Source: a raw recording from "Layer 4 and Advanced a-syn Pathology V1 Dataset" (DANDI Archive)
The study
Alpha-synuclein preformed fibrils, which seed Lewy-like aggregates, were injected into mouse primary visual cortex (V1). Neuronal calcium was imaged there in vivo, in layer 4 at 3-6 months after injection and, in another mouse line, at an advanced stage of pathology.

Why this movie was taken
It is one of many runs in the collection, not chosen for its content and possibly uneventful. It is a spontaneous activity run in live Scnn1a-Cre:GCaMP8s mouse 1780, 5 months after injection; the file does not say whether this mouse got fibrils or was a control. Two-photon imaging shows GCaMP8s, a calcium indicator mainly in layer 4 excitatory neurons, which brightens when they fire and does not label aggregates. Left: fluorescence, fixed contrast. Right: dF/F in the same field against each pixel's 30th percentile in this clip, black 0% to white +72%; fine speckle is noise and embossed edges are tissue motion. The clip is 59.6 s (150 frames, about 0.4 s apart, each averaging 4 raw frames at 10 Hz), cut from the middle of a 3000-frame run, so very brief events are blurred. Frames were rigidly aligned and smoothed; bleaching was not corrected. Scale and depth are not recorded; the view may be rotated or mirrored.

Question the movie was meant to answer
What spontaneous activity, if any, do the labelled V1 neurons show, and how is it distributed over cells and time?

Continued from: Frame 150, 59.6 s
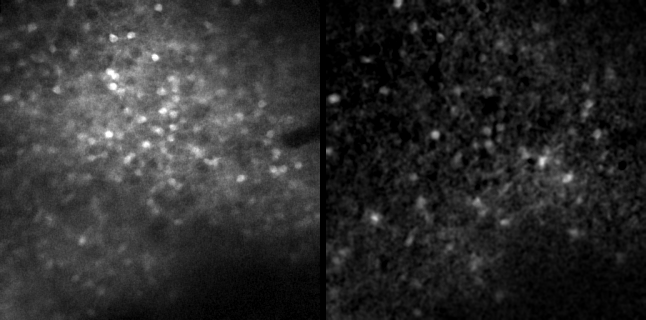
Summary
Layer 4 excitatory neurons in V1 integrate thalamic and recurrent input under inhibitory control. When they spike, calcium enters and GCaMP8s brightens; the signal falls as calcium is cleared. Over the minute, activity passed among small, changing sets of neurons, several of which took repeated turns. Loosely overlapping firing at 1.6-2.0 s ebbed by 2.8 s, and scattered cells switched on again at 4.8-5.2 s. Individual neurons then led in turn, with a weak broader rise at 14.4 s that returned at 16.0-16.4 s, strong single cells at 15.6-17.2 s, and a second burst in some of them at 18.8 s. The network was nearly quiet at 26.4 s, then a sparse bout followed, with two earlier leaders firing strongly from 28.4 s and fresh firing at 32.4 s. Vessel-side neighbours rose together at 36.4 s, a lull came at 41.6 s, and dense-group cells fired in overlapping turns at 44-48 s. The clip ended in a weak, diffuse rise. Most signals faded over one to several seconds, while a few neurons stayed active or returned.

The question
The movie answers this partly. The labelled neurons are spontaneously active, and firing is sparse, staggered and unequal. Of 198 cell-sized sites, a median of 4 are above 36% dF/F in any frame and at most 14 (at 2.0 s); about half never get there, and the ten most active sites supply 44% of the active time. Active cells lie in the dense group, the sparse region, near the vessel and at the margins. No field-wide synchronous burst appears: after local haze is subtracted, the broadest overlap is 17 sites at 47.2 s, barely above what independently time-shifted cells give (up to 16), whereas another spontaneous clip from this mouse clearly exceeds that expectation (47 of 327 sites against 33). Overlap does vary somewhat more than chance over the minute, so weak shared drive is possible, as suggested locally at 18.8, 22.0 and 36.4 s. Spike counts, brief events and true synchrony remain unresolved because of averaging, saturation and tissue motion, including possible depth shifts. With treatment unknown, nothing here can be attributed to synuclein.

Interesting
First, two margin neurons dominate. One saturates at 0.0 s, is weaker at 5.2 s, nearly quiet at 17.2 s, saturated again at 32.4 s and near baseline at 59.6 s. The other is silent until 22.0 s and then strongly raised for most of the remaining time, about half of the whole clip. They could belong to a highly active minority. I am fairly sure that they recur, but not why. Event rates across all 3000 frames, compared between control and fibril mice, would test this.

Second, haze and the number of active somata fall together at about 11.6, 26.4 and 41.6 s. Arousal or shared input might switch the network between states; in superficial V1, neuropil signals are coherent over at least 200 μm and depend on brain state (PMC5519560). Against this, near 12 and 41.6 s resting cell contrast dims by about the same 10% as the haze, and the vessel dims too, as a light or focus change would do; at 26.4 s the haze falls more than the cells, so reduced neuropil input is likelier there. Confidence is low; pupil and running records, with a calcium-independent reference label, would help.

Third, thin processes brighten with strongly active somata near 15.2, 28.4 and 33.6 s, possibly dendrites carrying back-propagating spikes. Confidence is moderate for the processes and low for the mechanism. Faster imaging of soma and dendrite in sparsely labelled cells, with depth controls, could test it.

